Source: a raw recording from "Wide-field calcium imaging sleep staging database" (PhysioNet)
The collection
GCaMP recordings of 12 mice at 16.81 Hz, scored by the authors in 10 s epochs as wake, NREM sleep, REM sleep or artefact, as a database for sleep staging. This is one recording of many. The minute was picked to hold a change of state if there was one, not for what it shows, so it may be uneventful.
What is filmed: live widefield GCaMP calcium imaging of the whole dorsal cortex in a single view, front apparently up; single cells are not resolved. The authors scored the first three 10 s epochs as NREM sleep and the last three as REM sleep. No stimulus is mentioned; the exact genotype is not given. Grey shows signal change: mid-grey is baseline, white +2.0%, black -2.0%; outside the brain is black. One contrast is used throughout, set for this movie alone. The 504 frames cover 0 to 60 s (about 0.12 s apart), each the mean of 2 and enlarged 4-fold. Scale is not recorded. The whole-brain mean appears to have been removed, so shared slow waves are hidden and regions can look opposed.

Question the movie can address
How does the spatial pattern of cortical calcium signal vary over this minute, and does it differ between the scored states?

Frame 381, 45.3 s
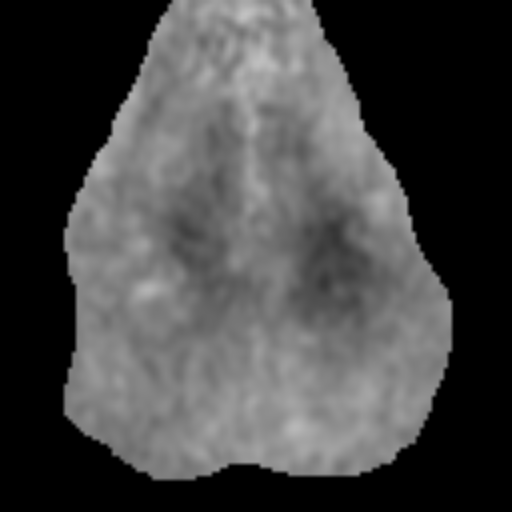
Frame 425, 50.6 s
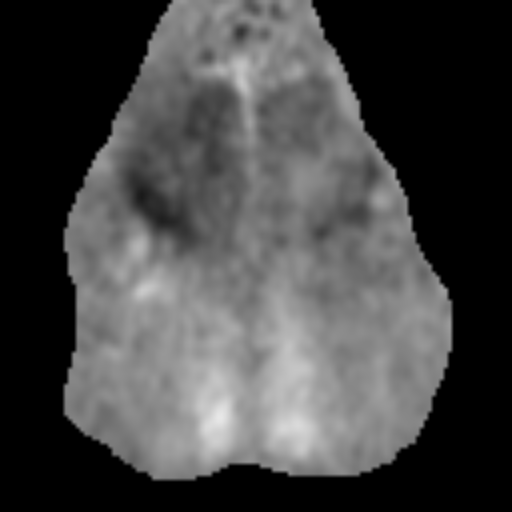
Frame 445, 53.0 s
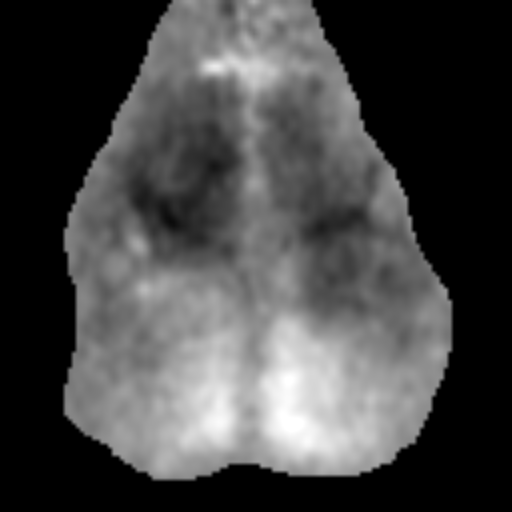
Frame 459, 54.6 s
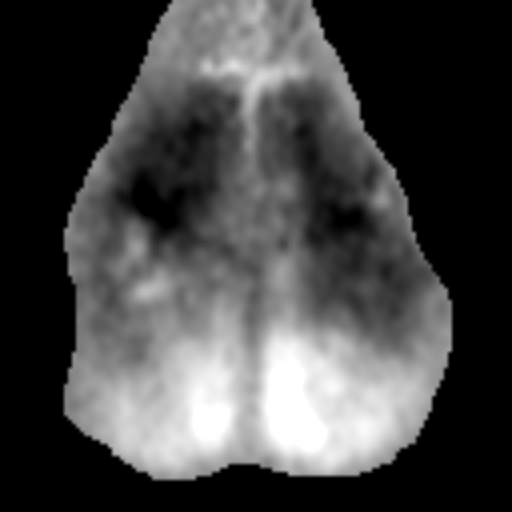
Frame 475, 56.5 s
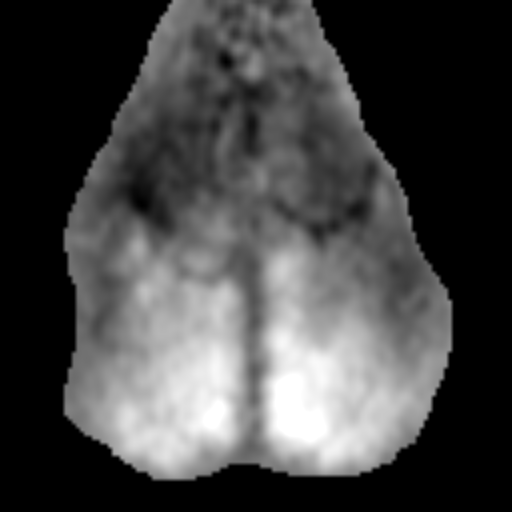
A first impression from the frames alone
Caudal retrosplenial cortex flickers before the late REM activation, starts it and is last to stay bright. Seen: faint caudal spots beside the midline appear before the sustained activation, on the side opposite the lateral patch at 45.3-46.2 s, on both sides at 47.8 s, and weakly at 49.5 s. At 50.6 s the caudal ends of the paired strips are brightest. The signal then widens forward and outward through 54.6-56.5 s and has drawn back toward the same caudal ends by 59.9 s. The notes describe recruitment outward from the midline, but not this caudal-to-rostral order or the precursors. Known: other mouse imaging reports retrosplenial/occipital activation in REM. Inference: a caudal site may have the lowest threshold or receive the earliest REM drive, and failed ignitions may come before a sustained one.

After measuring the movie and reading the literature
REM midline activation does not start caudally
In one mouse, neither of two REM activations of the midline cortex began at its rear end, although in both the rear reached nearly full strength first and stayed brightest, and whether this reflects nerve cell activity, blood flow or processing is untested.

Not testable here, first: the cause. There is no raw un-subtracted signal, blood-volume channel or EEG, and only one mouse has a readable onset.

About 20 s into scored REM, paired strips beside the midline (retrosplenial and medial visual cortex) brighten from about 0.5% to 1.6-2.0%. The claim was that the caudal end flickers first, starts the event and stays bright longest.

Starting it fails: caudal-first start in 0 of 2 timed activations. In this movie a bilateral patch at rows 75-76 appears at 49.5-50.0 s while the caudal end dips; caudal rows rise at 50.24-50.48 s. The rostral-minus-caudal change, which mean removal cannot create, is about 1%. In Ms6_fc5 all rows rise together at 10.0-10.6 s. The rostral patch is therefore not a general trigger either.

Widening forward holds. Scaled to its own plateau, each row reaches 75% later the further forward it lies, broadly, in 2 of 2 activations and 4 of 4 hemispheres of the one mouse: 52.4-52.9 s caudal to 53.3-55.0 s forward here, and 15.0 to about 17 s in fc5. This went against my first reading, that caudal gain alone explained the widening. Saturation affects the main movie's right strip heavily, but fc5 hardly (0-9%).

Staying brightest holds in part. Row 104 has fallen 0.06-0.17% by the end, rows 74-92 by 0.45-0.69%, but the movie stops before the event does. In fc5 and fc11, caudal rows fall last in 3 of 4 hemispheres; fc11 left does not.

Failed precursors are not supported. The early caudal signal is a bilateral plateau; NREM windows of equal length match or exceed its mean and peak. Its spot-like prominence is, however, the highest before ignition.

Could processing have made it? The excerpt supplies one onset per movie. Pairwise frame averaging cannot explain lags of a second. Mean removal could shift threshold times in low-amplitude rostral rows, and blood volume rises posterior-first in REM (PMC13408869), so the seconds-long build-up may not be neural.

The nearest paper, PMC9653484, already reports retrosplenial and visual dominance in mouse REM, events spreading from retrosplenial cortex, and REM-like states in NREM. Left as new is only the order along the strip: non-caudal start, caudal-to-rostral build-up, in one mouse. Lowest threshold, earliest REM drive and phasic REM are untested.

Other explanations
1) Caudal ignition with failed precursors (first reader): about 7%. Against: caudal-first start in 0 of 2 activations; equal NREM caudal rises lead to nothing. For: prominence highest just before ignition, and caudal-to-rostral build-up 2 of 2.
2) A mid-retrosplenial/medial parietal transient triggers the activation: about 12%. For: 1 of 2 activations; no other rise in 1.4-48 s is as strong on both sides, and weaker bilateral rises precede a random time by under 1 s in 5% of cases (thresholds chosen after seeing the event). Against: absent in fc5; one-or-two-sided rises precede a random time in 26% of cases; the 37.0 s transient leads to nothing sustained.
3) Fixed caudal gain: explains absolute-threshold order and visibility. It does not by itself explain the order after scaling each row to its own plateau in fc5, where saturation is 0-9%, so I lower this from my first draft.
4) Blood-volume residue: a real possibility for the seconds-long build-up, since REM blood volume rises retrosplenial-first (PMC13408869). About 20% as main cause of the build-up; unlikely for sub-second steps.
5) Whole-brain mean removal: cannot create a rostral-caudal difference, but a rising removed mean can shift each row's threshold time, more so in low-amplitude rostral rows. Not excluded for the build-up order.

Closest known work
Nearest opened: PMC9653484. Same: mouse cortex-wide GCaMP; REM dominated by retrosplenial and visual activation with low sensorimotor signal; transient events that 'often occurred as a spreading activation pattern starting from the RSP' (caption of Fig. 4c suggests this is shown; Supp. Fig. 13, Movies 4-5); stronger in phasic REM, tied to eye movements and pontine waves; REM-like states oscillate in NREM and increase in the 20 s before REM. Differs / left as new: the passages read do not give an order within retrosplenial cortex along its length.
PMC13408869 (opened): blood volume rises first in retrosplenial/posterior cortex, reaching anterior about 15 s later around REM. Same posterior start; vascular and slower.
PMC9705305 (opened): rat ultrasound; strong retrosplenial blood-volume rise in REM, cortex in phasic bouts.
PMC13181125 (abstract only): anterior and posterior dorsal RSC differ in inputs; awake navigation.
PMC8219679 (abstract only): hippocampus-RSC theta interaction in phasic REM, rats.

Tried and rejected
Lagged cross-correlation of rostral and caudal rows in three Ms6 movies: weak (r 0.18-0.44), lag signs inconsistent, so no general travelling direction. Peak-by-peak timing: caudal maxima fall both before and after rostral peaks. A 20% own-plateau threshold in left rows 62-74 is within noise (0.06-0.13%), so I replaced it with fixed-size and held-1-s tests. Absolute threshold in fc5 gives caudal first, held from 14.8 s against 16.7-17.7 s in rows 68-80, but this partly reflects larger caudal gain; own-plateau scaling removes it at 25% and keeps it at 75%. A second fc5 surge (22-27 s) gives mixed order and is not counted. Ms12 rises at about 33-39 s in all rows, unusable orientation. Ms11 artefact after 33 s.

